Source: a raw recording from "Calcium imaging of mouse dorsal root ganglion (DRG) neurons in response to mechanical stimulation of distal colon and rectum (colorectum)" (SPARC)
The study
Mouse colorectum, spinal nerves and T12 to S1 dorsal root ganglia (DRG) are kept connected ex vivo in warm Krebs solution. The collection was made to characterise colorectal afferents' chemosensitivity and locate them among ganglia; mechanical stimuli (distension, mucosal shear) come before chemicals.

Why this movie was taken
One of many recordings, not selected for its content. It shows the L5 ganglion of a female mouse, 16 weeks, zymosan group. The stimulus, read from the file name, is probably graded colorectal distension (15 to 60 mmHg); onset times are not recorded. VGLUT2 sensory neurons express GCaMP6f, brighter when calcium rises; only a small share of a ganglion's neurons serve the colon. Widefield. Top: fluorescence as deposited, reduced in size. Bottom: same field, aligned, each spot's rise over baseline relative to its surroundings (black none, white 4%), lightly smoothed; it hides whole-field changes, and focus shifts, movement or debris can light it up. Rings or crescents there during shifts are probably dust. 175 frames, 0 to 34.8 s, one kept in 12, so brief events can be missed. Scale not recorded.

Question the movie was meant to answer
Do any neurons in this ganglion change calcium during the recording, and if so which, where and when?

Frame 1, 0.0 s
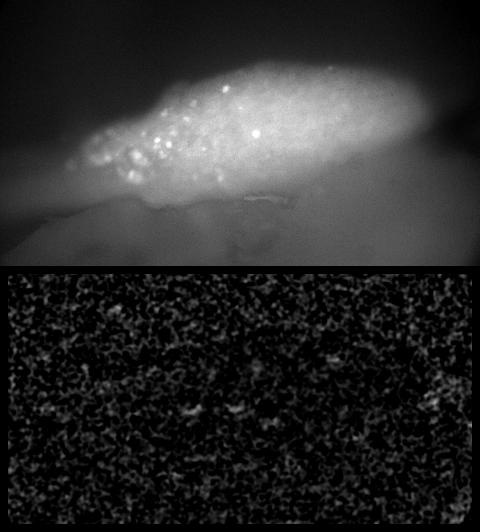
This L5 ganglion houses the cell bodies of sensory neurons whose axons split in two, one branch running to the body and the other to the spinal cord. Most L5 neurons serve the hindlimb, and in other work colorectal afferents concentrate mainly at L6–S1 and around the thoracolumbar junction, so few or no responders would be unsurprising here. When distension stretches the gut wall, mechanosensitive endings depolarise and fire. Spikes that invade the soma open voltage-gated calcium channels, and GCaMP6f in the VGLUT2 neurons brightens within a fraction of a second, then decays more slowly. Graded pressure, if that is the stimulus, would test threshold and intensity coding; zymosan, an inflammatory irritant, can sensitise such afferents in other studies.

At the start, the ganglion appears to be at rest. Bright somata cluster toward one tapered end, with a few isolated ones farther along, above a diffuse glow probably from out-of-focus neurons and neuropil. Their steady brightness could reflect strong expression, high resting calcium, shallow position or damage, so it does not establish firing. The change map shows only grain and faint crescents, more likely dust or movement than neurons, and no convincing soma-shaped calcium rise.

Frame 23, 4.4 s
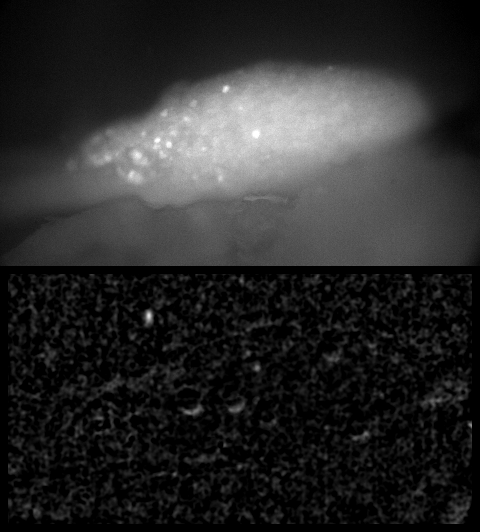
The L5 neurons still give no convincing sign of firing. The bright somata at the tapered end and the isolated ones farther along keep their brightness, and no soma-shaped rise builds over any of them. This fits an unstimulated baseline, a stimulus below threshold, or a ganglion with few colorectal afferents; with onset unmarked, the movie cannot yet separate these.

The one new strong signal in the change map is not a neuron. It appears by about 3 s in the bath beyond the ganglion's edge, shifts slightly, and is sharpest at 4.4 s. A soma would brighten in place inside the ganglion, so this is probably drifting debris. The paired crescents stay put, supporting the dust or movement reading. A faint dot within the broad part of the ganglion matches no obvious bright soma and was already hinted at the start; it barely exceeds the grain, so a weak response there remains unproven.

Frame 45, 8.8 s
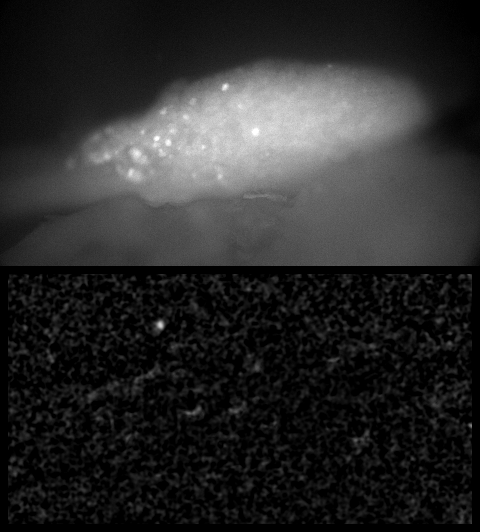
The L5 neurons remain without a detectable calcium response, but their ganglion makes its first abrupt move. It lies still until 6.6 s, then between 6.8 and 7.0 s it is carried toward the bath by a fraction of a soma's width, and it holds there, creeping slightly farther, to 8.8 s. A sudden shift that is then held suits a sustained pull, such as a pressurised colon tugging on the attached nerves, better than fluctuating bath flow. A single shift cannot establish that distension has begun.

Somata in the tapered cluster and the isolated bright ones hold steady through the move, with no localised rise that builds and decays. The faint dot in the broad part keeps about the same level it has had since the start, with only small flicker, so it is no response to the shift.

The strongest signal again lies outside the neurons. It approaches the ganglion's margin by 5.8 to 6.6 s, then is back in the bath by 8.0 s, changing shape as it goes. A cell body cannot travel like this, so drifting debris remains the best reading, though one particle may have replaced another. The faint line along the margin is probably an edge effect of movement.

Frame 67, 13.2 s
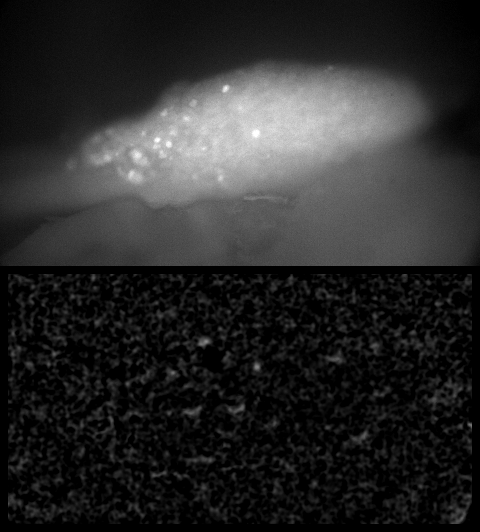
The L5 neurons still show no clear calcium response, while the pull on their ganglion ends. The tissue stays displaced until 11.6 s, then drops back almost to its starting place by 11.8 s, completing a hold of nearly 5 s. Published recordings from this type of preparation distend the colon in 5 s pressure steps (PMC6513768), so this was probably the first and gentlest step, transmitted through the nerves. No soma brightens with its onset, its hold or its release.

The faint dot in the broad part of the ganglion stays at its usual level throughout, apart from one slightly brighter sample at 13.2 s. A neuron driven by the stretch should have changed when the pull began or ended, so the dot is a poor candidate.

The bath particle stays bright until about 11.6 s and reaches the ganglion's margin as the tissue falls back. There it flickers, bright on the bath side and dark where it overlies the glowing tissue at 12.0 and 13.2 s. An object crossing the edge would do this, blocking ganglion light where it overlaps; a firing cell would not.

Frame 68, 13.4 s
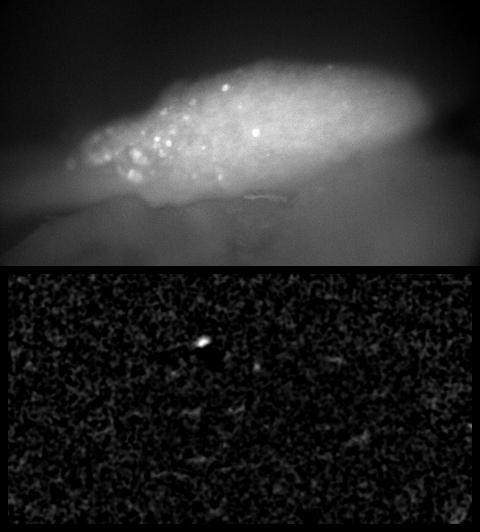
The L5 ganglion begins a second move toward the bath, about 6.5 s after the first, and its neurons give no secure calcium response. The tissue starts from almost its resting place, as it would if a second pressure step were beginning, although one sample cannot show how far it will go.

A spot at the margin brightens abruptly at the same moment. Within 0.2 s it goes from dim to near the 4% ceiling. GCaMP6f can rise this fast when a burst of spikes invades a soma, so speed alone does not exclude a neuron. However, this spot was already bright at 12.2 s and faded again before now, no distinct cell body lies there in the raw image, and the dark patch beside it marks where something overlies the tissue. The bath particle lodged at the edge and nudged by the moving ganglion is more likely.

The tapered cluster and isolated bright somata stay steady, and the faint dot in the broad part keeps its usual level.

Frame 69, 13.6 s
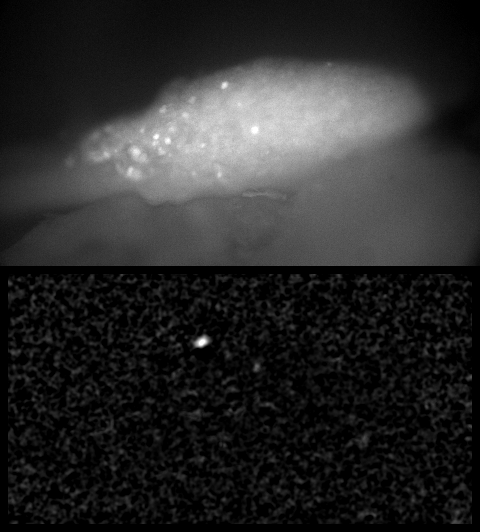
The L5 ganglion is now carried well beyond its first displacement, to more than one and a half times as far, and still no neuron shows a secure calcium response. Held pulls of increasing size are what graded distension would transmit through the nerves, so the second, stronger pressure step has probably begun. The bright somata stay steady through it, so the tissue moves without evident firing.

The marginal spot holds its place relative to the tissue and stays near the 4% ceiling, slightly rounder. Debris stuck to the surface or pushed along by the edge would travel with the tissue in this way. A neuron that had just fired could look similar, because GCaMP6f outlasts the spikes, but the spot sits at the boundary with the bath where the particle has been flickering since about 12 s, and no obvious soma lies beneath it. The display ceiling hides any peak, so smooth decay in place would be needed to favour a cell.

The dark patch and crescents fade as the tissue moves, and the faint dot in the broad part remains at its usual level.

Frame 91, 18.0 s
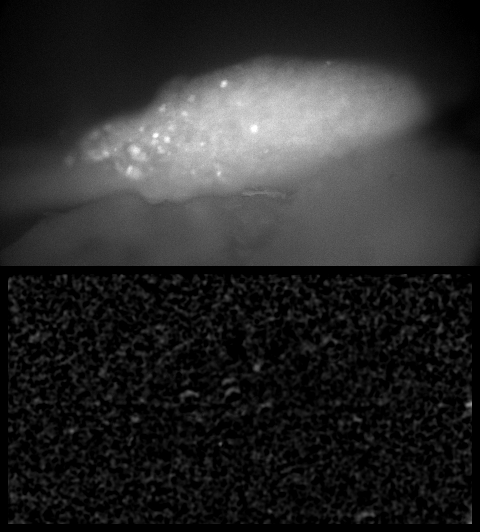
The L5 ganglion stays pulled toward the bath from 13.6 to 18.0 s, creeping slowly farther, and shows no convincing calcium response. The creep suits soft nerve and connective tissue yielding under a steady load, so this is probably the hold of a second pressure step. By about 17 to 18 s tiny bright points have grown faintly at the tip soma and the soma near the lower margin. They build with the creep rather than with an abrupt onset, as a slow change of focus would; slowly rising calcium is possible but less likely.

The marginal spot now behaves as debris. From 13.6 to 16.6 s it slides along the ganglion's edge toward the isolated bright soma near that margin, flickering and slowing as it goes, then is gone by 17.2 s. A soma's GCaMP6f signal would fade in place. A particle probably moved along the tissue surface and lost its contrast where the background changes from dark bath to glowing ganglion.

The other somata keep steady brightness, and the faint dot in the broad part neither builds nor fades. The crescents return on the other side of their rings, fitting movement over dust.

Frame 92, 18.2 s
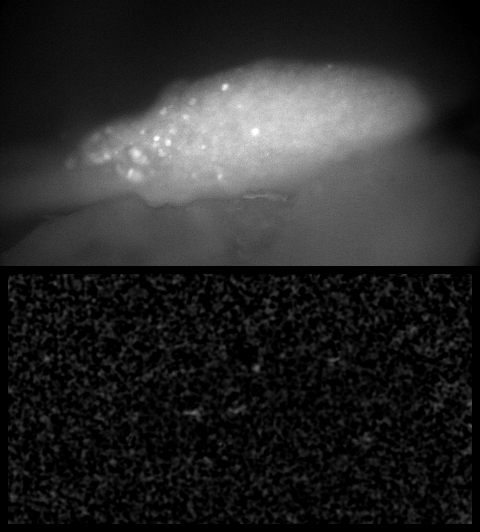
The L5 ganglion is released again, falling back from the bath by more than half of its displacement within 0.2 s, and its neurons show no new calcium response. The tapered cluster, the isolated bright somata and the tissue margin move together. This ends a hold of nearly 5 s, the same length as the first, so the end of a second, stronger pressure step is now the most likely cause; irregular bath flow would hardly repeat the duration.

The faint points on the tip soma and the lower-margin soma shrink with the recoil. GCaMP6f could lose much of its signal this fast, but loss in step with the tissue favours focus.

The crescents jump from one side of their rings to the other, and a fainter arc toward the broad end switches in the same way. Cells would not swap lit edges together, so this strengthens the reading of dust exposed by tissue movement. The faint dot in the broad part keeps both its place on the tissue and its level through the jump, so it belongs to the tissue but shows no change that would report firing.

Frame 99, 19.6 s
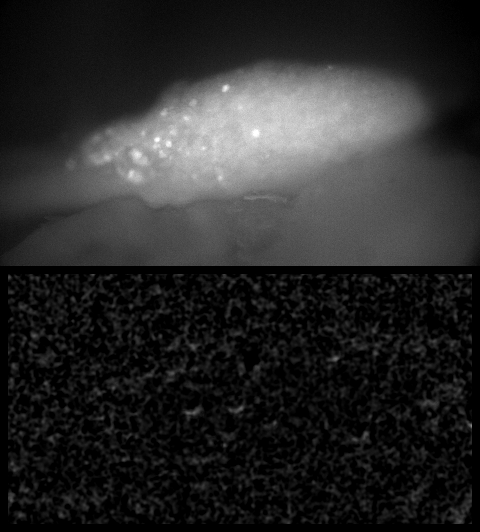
The L5 ganglion relaxes toward its starting place, quickly at first and then more slowly, as elastic tissue does after a load is removed. Its neurons show no clear calcium response. The tapered cluster and isolated bright somata move together and keep their brightness. If the earlier holds were pressure steps, this is the rest between them, and no afferent fires detectably after the stretch.

A faint line appears along the margin beside the cluster by 18.4 s and weakens by 19.6 s. A slightly brighter point on it appears and fades with the line, so it is more likely a moving tissue edge than a cell firing. The crescents stay lit on the same side, as dust under a displaced ganglion would.

The faint dot in the broad part keeps its level until 18.4 s, then vanishes by 18.8 s as a dark patch slides onto it from the margin where the bright particle had disappeared. The particle probably drifted over the ganglion and blocked its glow. The loss is therefore shadowing rather than calcium clearance, and the dot's earlier steady level gives no evidence of firing.

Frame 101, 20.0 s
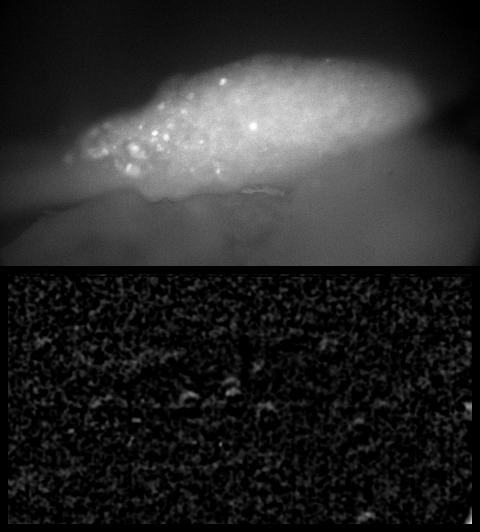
The L5 neurons still show no clear calcium response as their ganglion is carried toward the bath a third time, now by about the width of a bright soma. The movement begins at 19.8 s and grows larger by 20.0 s. The tapered cluster, the isolated somata and the strip of tissue along the opposite margin travel together, so the preparation moves as a block. Each pull has been larger than the last and they begin about 6.5 s apart, which makes a third, stronger distension step tugging on the nerves the likeliest cause.

The crescents almost vanish at 19.8 s, then reappear on the opposite side of their rings at 20.0 s. This fits tissue sweeping over fixed dust, not cells clearing and regaining calcium within 0.4 s.

Tiny specks appear at 20.0 s among the clustered somata and at the soma near the lower margin. Published L5 colorectal afferents all responded only at noxious pressures (PMC6513768), so firing at a stronger step would be plausible. However, the specks are smaller than cell bodies and arise together during the largest step so far, so sharper focus or imperfect alignment is likelier.

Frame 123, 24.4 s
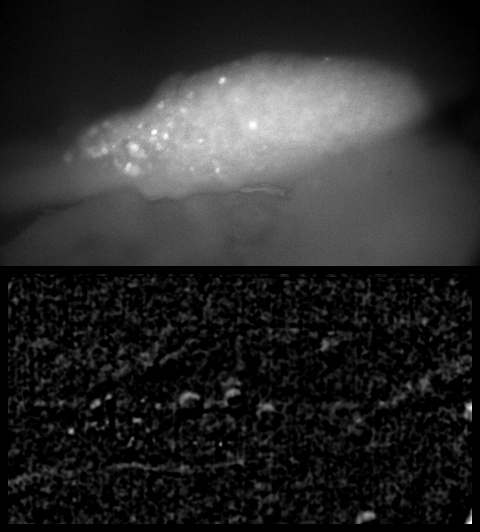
The L5 ganglion stays pulled toward the bath, creeping slightly farther, and gives no secure calcium response, although the specks among the tapered cluster have become a lasting pattern. They strengthen between 20.0 and 22.2 s, then hold near one level to 24.4 s, well below the 4% ceiling. Several lie on bright somata, including the outlying one at the ganglion's tip and the soma near the lower margin. Sustained distension, now the probable cause of the pull, could hold calcium raised in slowly adapting afferents.

Their form argues against it. The centre of the tip soma and that of the lower-margin soma brighten by about 5%, but the total light from each cell above its surroundings hardly changes, because the outer parts dim. Calcium entering a cell should brighten the whole of it, whereas better focus gathers the same light into a smaller spot. Both cells also showed the beginning of this pattern during the smaller pull that ended at 18.0 s.

The dark particle settles over the broad part of the ganglion and hides the faint dot there again. If the tip soma stays lit after the ganglion moves back, calcium becomes more plausible; if it vanishes, focus is confirmed.

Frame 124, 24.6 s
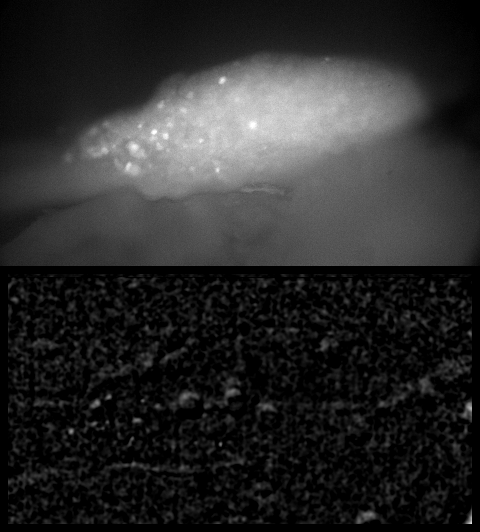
The L5 neurons show no new calcium response over this 0.2 s, and their ganglion stays fully displaced toward the bath. The specks among the tapered cluster keep their places and shapes, and no soma brightens. The tip soma's spot and the crescents both look slightly dimmer in the change map, yet neither the tissue's position nor the fluorescence of the tip or lower-margin soma falls detectably. Neurons that had stopped firing would lose signal in the fluorescence itself, and dust would not dim with them. The shared softening is therefore probably a product of the map's smoothing over time.

The test I set at 24.4 s is still open: the pull, probably a held distension step, has not yet been released, so the tip soma remains an unproven candidate.

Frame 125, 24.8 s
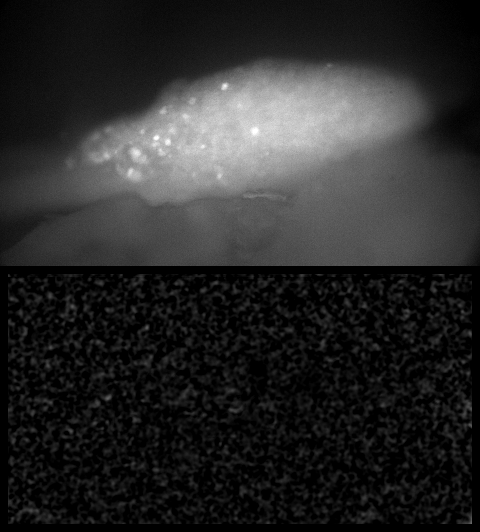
The L5 ganglion springs back toward its earlier position, away from the bath, and the apparent activity in its neurons disappears with that movement. The tapered cluster, the isolated bright somata and the tissue margin shift together within 0.2 s, while the specks, crescents and margin lines sink into the grain. This answers the test I set at 24.4 s: the tip soma's spot does not survive the return, so it was most likely a product of focus rather than calcium. GCaMP6f can lose much of its signal in 0.2 s, but neurons would hardly clear calcium in step with dust and tissue edges.

The bright somata keep their brightness, so no neuron here has a secure response, although one below the grain could be missed. The release ends a third hold of nearly 5 s. Three holds of equal length and rising size match the 5 s graded steps used in published distension recordings (PMC6513768), so the end of a distension step is the probable cause. No pressure trace confirms it.

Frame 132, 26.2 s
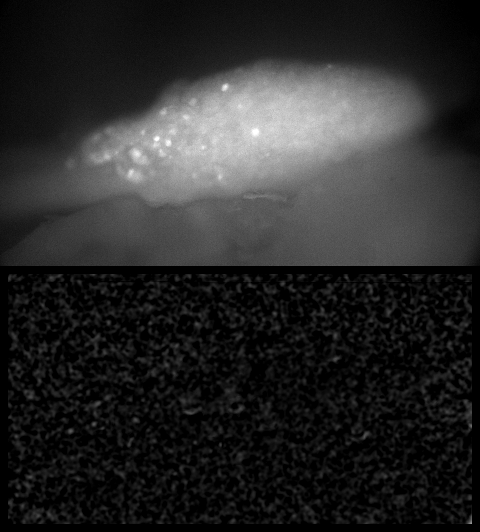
The L5 neurons show no calcium response as their ganglion settles after its recoil. It keeps easing away from the bath until 26.0 s without overshooting its starting place, as soft tissue relaxes after a pull ends, then begins to move slightly toward the bath again at 26.2 s. The tapered cluster and the isolated somata hold their brightness. The crescents return by 25.0 s, hold to 26.0 s and weaken at 26.2 s, following the tissue. If distension steps caused the holds, this is the rest between two of them.

A faint streaky band inside the bath-facing margin, beside the cluster, comes and goes with the crescents. It outlines no cell body, so a shifting tissue edge explains it better than several neurons firing together.

At 26.2 s, tiny specks reappear at about the tip soma and a neighbour as the crescents weaken. They barely exceed the grain, and the fluorescence of the tip soma itself does not rise clearly, so they do not revive it as a responder; a rise lasting while the tissue stays still would.

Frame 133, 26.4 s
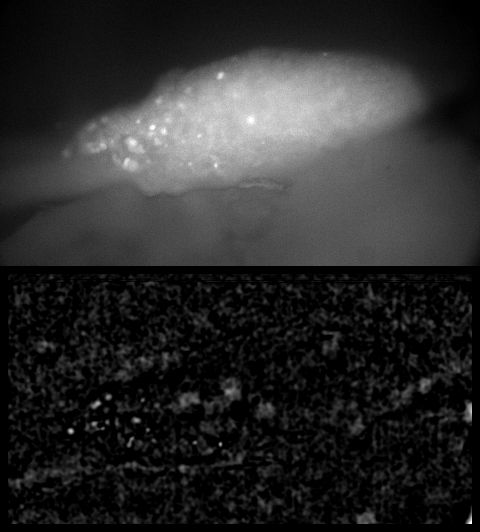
The L5 ganglion is jerked toward the bath within 0.2 s, farther than in any earlier pull, and several neurons in the tapered cluster seem to light up with that jump. The isolated somata and the tissue strip along the opposite margin travel with it. This is the fourth and largest move, beginning about 6.5 s after the third, so the strongest distension step tugging through the nerves is the probable cause. Four graded steps are what the published protocol uses (PMC6513768).

Small spots appear on the tip soma, parts of the cluster and the soma near the lower margin, much the same set as during the earlier displacement toward the bath. In the raw image the lower-margin soma sharpens while the bright mid-ganglion soma softens slightly, so the tissue has probably tilted through focus. Broad patches replace the crescents, as fixed dust under a larger shift would produce. High-threshold afferents would be expected to fire now, so a modest calcium rise hidden in this movement cannot be excluded.

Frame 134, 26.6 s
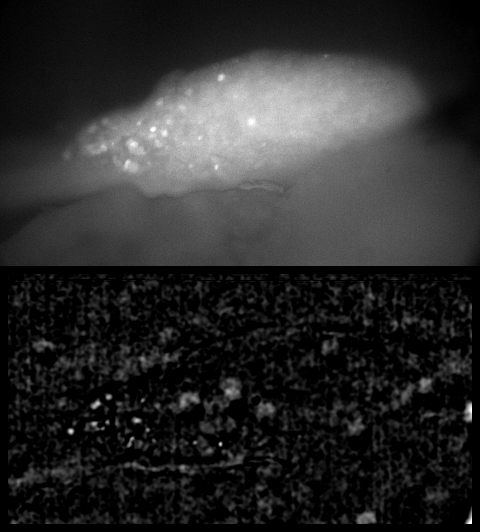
The L5 ganglion eases slightly back from the bath after its jump, and its neurons show no new calcium response. The tapered cluster, the isolated somata and the strip along the opposite margin all shift together. A brief overshoot followed by a held displacement would follow a sharp pull on elastic nerves, so the fourth and strongest distension step has probably just begun.

The spots on the tip soma, parts of the cluster and the soma near the lower margin keep almost the same places, shapes and strength. Firing neurons could look like this, since GCaMP6f would lose only part of its signal in 0.2 s. However, several spots are still slivers, and the broad patches and the line along the lower margin persist or strengthen with them. A lasting change in tilt or focus, not fully reversed by this small sideways return, is therefore more likely. The spots outlasting a partial return is only weak support for calcium; persistence after the margin line and patches disappear would be stronger.

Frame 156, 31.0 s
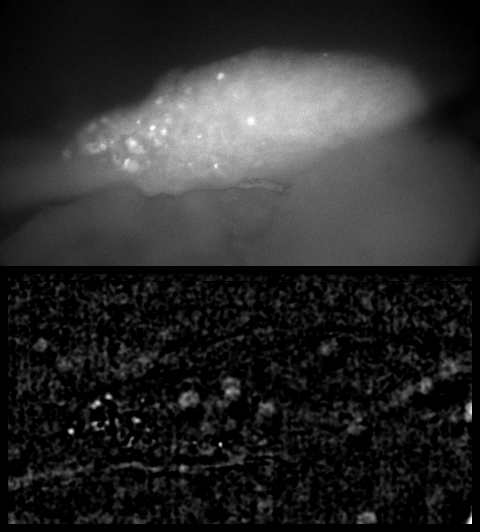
The L5 neurons settle into a steady state, with no calcium event that rises and decays. Their ganglion stays displaced, creeping slightly closer to the bath by 31.0 s, as tissue yielding under the strongest distension step probably would. The spots on the tip soma, parts of the tapered cluster and the lower-margin soma hold almost the same places and shapes for over 4 s, and the fluorescence of the first and last does not sag.

That plateau excludes a single brief burst, because GCaMP6f would then fade within a second or so. Steady firing by slowly adapting afferents under a held distension could sustain it. However, their rates would probably sag or differ between cells, whereas the spots, the margin line and the mid-ganglion patches all persist together. The centres of the tip and lower-margin somata stand out more than 40% further above their surroundings than at rest, yet each cell's total excess light changes by only about 1%, since its outer parts dim. Calcium would brighten the whole cell, so a held change in focus is much likelier for these two. A bright soma within the cluster gains about 5% in total light and is less clear-cut. The persistence test from 26.6 s stays open, since the margin line and patches never clear.

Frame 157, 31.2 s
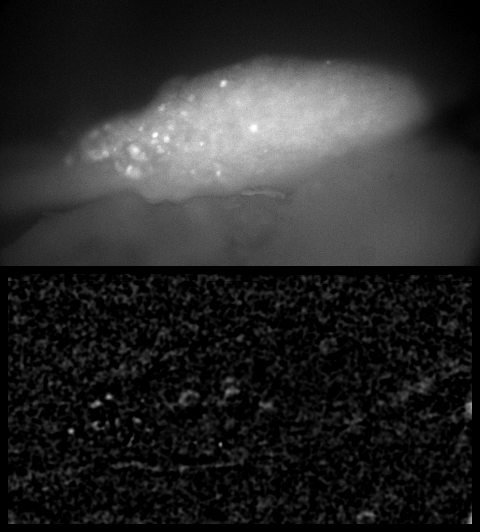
The L5 ganglion recoils away from the bath within 0.2 s, and the apparent activity in its neurons weakens with that movement. The tapered cluster, the isolated somata and the strip along the opposite margin travel together, as they would if a pull through the nerves were released. The hold lasted nearly 5 s, like the three before it, so the fourth distension step has probably ended.

The spots on the tip soma, parts of the cluster and the lower-margin soma all dim after their plateau of over 4 s, while the margin line fades and the mid-ganglion patches shrink toward crescents. In the raw image the lower-margin soma blurs, reversing its sharpening at 26.4 s, so focus rather than calcium probably set its brightness. Neurons that stopped firing could dim this fast, but dust and tissue edges would not dim with them. The persistence test from 26.6 s now leans toward movement, though weak spots remain alongside the line and patches while the tissue is still partly displaced.

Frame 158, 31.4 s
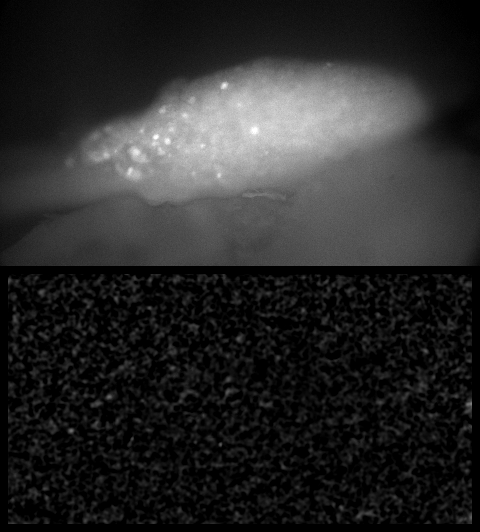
The L5 ganglion continues its recoil away from the bath, and the apparent activity in its neurons sinks almost into the grain. The tapered cluster, the isolated somata and the tissue edge all shift together again, as they would while tension through the nerves was still easing after a distension step.

Only faint remnants stay lit on the tip soma, two small points in the cluster and the lower-margin soma. The margin line nearly vanishes and the mid-ganglion patches shrink to weak arcs. GCaMP6f clearing after firing stopped could leave such remnants, but a thin sliver among the somata lingers and fades with them, and the ganglion has not yet regained its starting place, so an incomplete return of position or focus is likelier. The lower-margin soma stays softer than during the hold, about as it was at 31.2 s, which fits focus set by the tissue's position. The persistence test from 26.6 s therefore gives no secure responder.

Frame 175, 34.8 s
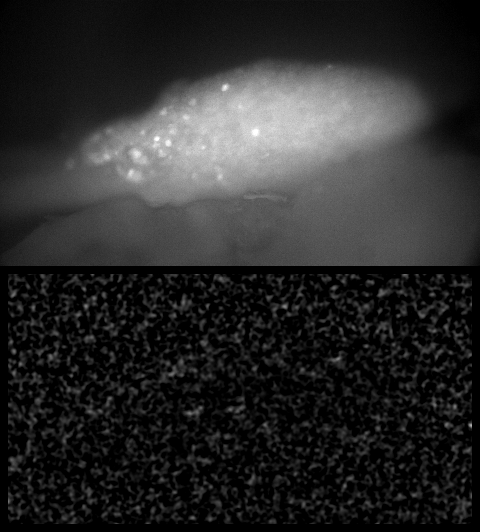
The L5 ganglion goes on relaxing after its last recoil and by 34.8 s rests close to its starting position, though not fully back, with no neuron showing a calcium response. The remnants on the tip soma, the cluster and the lower-margin soma sink into the grain by 32.0 s and do not return, which closes the persistence test from 26.6 s against sustained firing. The lower-margin soma softens again while the mid-ganglion soma looks crisper, the reverse of 26.4 s, so tilt through focus probably produced those spots.

The crescents return by 32.0 s, and a diffuse band inside the bath-facing margin grows to 33.2 s, then weakens. Both also followed the recoil at 24.8 s, so they track tissue position rather than firing. The stronger grain at 34.8 s is widespread noise, not neurons.

Over the recording, no neuron shows a secure response, although four pulls of nearly 5 s each and of rising size were probably the four distension steps transmitted through the nerves. Modest calcium rises could have been masked at the later, larger onsets, so this does not prove that L5 lacks colorectal afferents.

